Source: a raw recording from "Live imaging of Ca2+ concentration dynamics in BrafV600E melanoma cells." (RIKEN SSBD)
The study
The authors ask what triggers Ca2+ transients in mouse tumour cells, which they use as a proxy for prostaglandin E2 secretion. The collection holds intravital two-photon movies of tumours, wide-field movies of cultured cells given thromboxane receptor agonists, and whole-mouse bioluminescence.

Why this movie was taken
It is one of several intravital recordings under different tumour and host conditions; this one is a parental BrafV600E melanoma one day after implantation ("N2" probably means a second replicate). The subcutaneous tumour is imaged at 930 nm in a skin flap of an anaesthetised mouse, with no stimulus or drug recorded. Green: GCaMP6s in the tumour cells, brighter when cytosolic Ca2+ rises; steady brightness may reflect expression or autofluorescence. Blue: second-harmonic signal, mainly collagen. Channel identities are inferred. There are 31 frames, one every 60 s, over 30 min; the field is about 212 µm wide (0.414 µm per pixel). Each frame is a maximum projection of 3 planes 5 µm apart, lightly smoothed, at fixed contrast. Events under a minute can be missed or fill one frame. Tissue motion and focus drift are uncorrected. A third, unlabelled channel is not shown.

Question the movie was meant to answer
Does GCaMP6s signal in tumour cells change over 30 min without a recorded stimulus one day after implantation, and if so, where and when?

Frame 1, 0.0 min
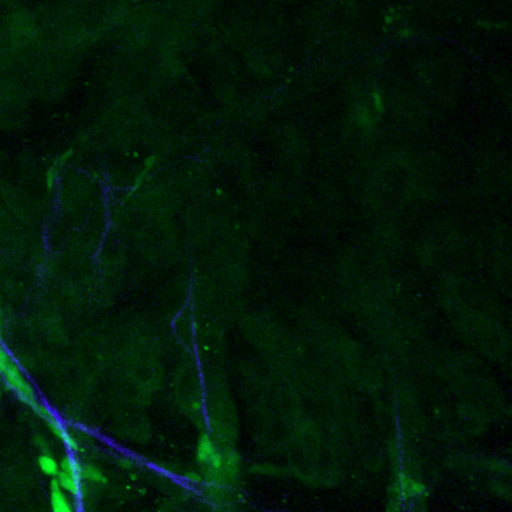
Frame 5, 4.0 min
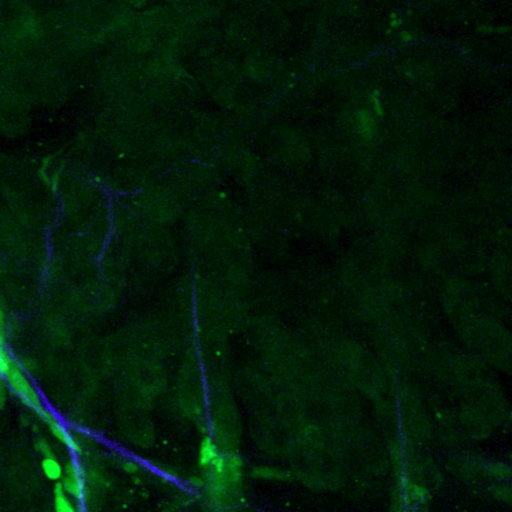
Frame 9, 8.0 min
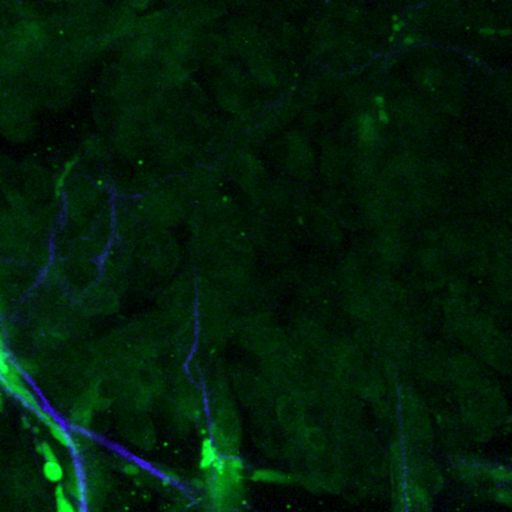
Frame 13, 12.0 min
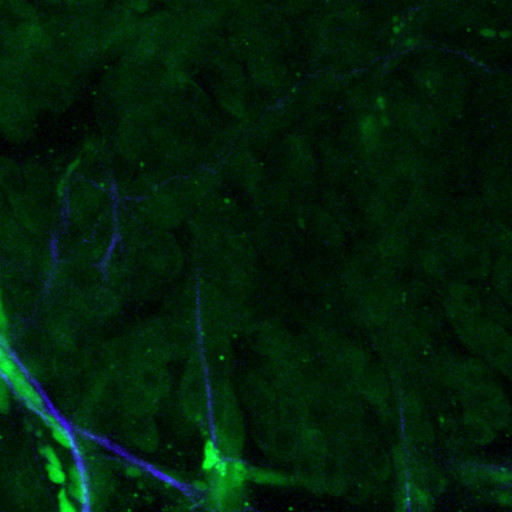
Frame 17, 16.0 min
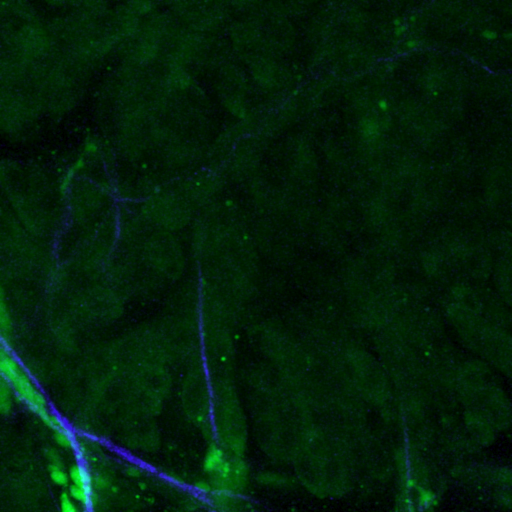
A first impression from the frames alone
One tapered cell probably fires at 1 min with neighbours and again at 18 min without them. Seen: the tapered cell's GCaMP6s signal is present at 1 min, absent at 2-17 min, present at 18 min and absent at 19 min. After drift correction the two positions agree within about 2 µm and the thin end points the same way. The round cell and spindle that lit up with it at 1 min stay dark at 18 min. Inference: this cell may be more excitable, or may sit near a persistent or recurring source of agonist, and coupling to its neighbours is not obligatory. A return to one place also argues against a passing cell or a single death event.

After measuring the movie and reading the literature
Same tumour cell lights up twice, neighbours once
In a one-day-old mouse melanoma, what is probably one small tapered cell flashes with calcium alongside two neighbours and, 17 minutes later, flashes again at the same spot while those two look dark, an ordinary kind of behaviour in other tumours of this dataset.

The deciding tests, a Ca2+-independent marker, separate planes and faster sampling, cannot be run here, and one test went against the claim: fixed texture around the tapered cell changed between its two flashes (0.89 early, 0.50 across), so the imaged depth was not constant. The claim kept is narrow: one cell, two events, one movie.

One day after implantation, most of the field is dark in the calcium channel, with rare flashes filling one sample. After drift removal, the tapered body and left-pointing tail seen at 1 min lie on those at 18 min. Without a rear lobe seen only at 18 min, the centroids are about 1 µm apart, and the frame-2 shape finds its best match one pixel from the predicted place. Random placement overlaps as well in 1 of 20,000 throws. In all other samples the site is at baseline. Both neighbours, strong at 1 min, are at baseline at 18 min by the same measurement.

'Alone' is weaker than 'again'. The rear lobe may be a small partner. Sampling 6 s movies once a minute would miss 15-17% of transients, and unlit neighbours may have left the volume. The maximum projection could also merge two cells at different depths; smoothing and fixed contrast could not create the flashes.

It is not special. In four other movies 1/14, 3/13, 12/56 and 10/112 strictly detected sites fire repeatedly, against at most one after shuffling positions. In the NOG host 7 of 7 eligible pairs fire together once and separately at another time (chance 2.0 of 2.6), and clear traces show it; the clodronate host gives 1 of 2, below chance (3.0 of 4.2), and Figure4D N2 none. Co-firing exceeds chance in two of four movies. So any coupling is loose and variable, and motion may contribute.

The simplest account is one cell with two stochastic transients, the grouped first flash being loosely coupled or coincidental. Excitability, an agonist source and coupling mechanism are all untested.

The probable source, Konishi et al. 2021, could not be opened. The nearest paper opened, Watabe et al. 2024, states that calcium transients are frequent in melanoma and reasons that PGE2 secretion there is repetitive. A review ties them to thromboxane-receptor signalling. What remains new is only the change of partners between two firings of one cell, an ordinary example of the activity the dataset was made to show.

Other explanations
1. Two cells, side by side in depth, sharing one projected place. For: texture at the site falls to 0.50, rear lobe and higher brightness at 18 min, 3-plane maximum projection. Against: body and left-pointing tail superpose to about 1 µm. About 0.13. A single-plane stack or a Ca2+-independent marker would decide; neither is available.
2. Neighbours fired near 18 min but were missed, or had left the imaged depth. For: 15-17% of transients would be missed at 60 s sampling; neighbour texture falls to 0.72; unlit cells are invisible. Against: baseline in the 17, 18 and 19 min samples (z at most 0.8). About 0.25; this weakens 'without neighbours', not the repeat.
3. Specially excitable cell or persistent agonist source. Two events cannot separate it from chance repeat firing. About 0.1.
4. Motion flash or passing debris. Against: same anatomy twice, stationary surroundings. About 0.02.
5. Single death flash. Against: fires again 17 min later (inference). About 0.01.
6. Not a tumour cell, or a slice of a larger one. Identity rests on GCaMP6s alone. Untested.
These are not all mutually exclusive, so they need not sum to one.

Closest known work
Nearest opened: PMC10945702 (passages read), Watabe et al. 2024. Same: spontaneous single-cell GCaMP6s transients, stochastic switch-like PGE2 discharge, and frequent Ca2+ transients in melanoma cited to Konishi 2021. Differs: MDCK cells and epidermis; the passages read do not follow which neighbours join a repeat firing. Left as new: only that a tumour cell's partners changed between two firings, in one cell here.
Konishi et al. 2021 (no PMC id found, not opened): probable source.
PMC9573598 (passages read): review; same receptor-driven transients, no single-cell timing in the passages read.
PMC11496778 (opened with three search words, no match): PGE2 discharge from engineered single cells; abstract only otherwise.
PMC9450890 (abstract opening only, a check, not opened): single-cell Ca2+ oscillations in fly gut.

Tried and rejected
One-frame event list for the whole movie: dominated near the lower edge by moving debris and collagen, not used for rates. Loose decoupling counts (13 of 13, 28 of 28 pairs): too permissive; replaced by strict masks with a chance null. Against decoupling as a general rule: strict co-firing pairs in the clodronate movie are fewer than chance (2 vs 4.2), one of its masks spans several segments of a chain, and no case occurs in Figure4D N2. In the NOG movie 7 of 7 pairs exceed the null mean 2.0 of 2.6, but pairs share cells and frame-wide motion was not excluded. Local texture test came out against a constant imaging plane. Weak puncta unusable as fiducials, and up-down flip 0.91. No search found repeat firing of single melanoma cells in vivo.

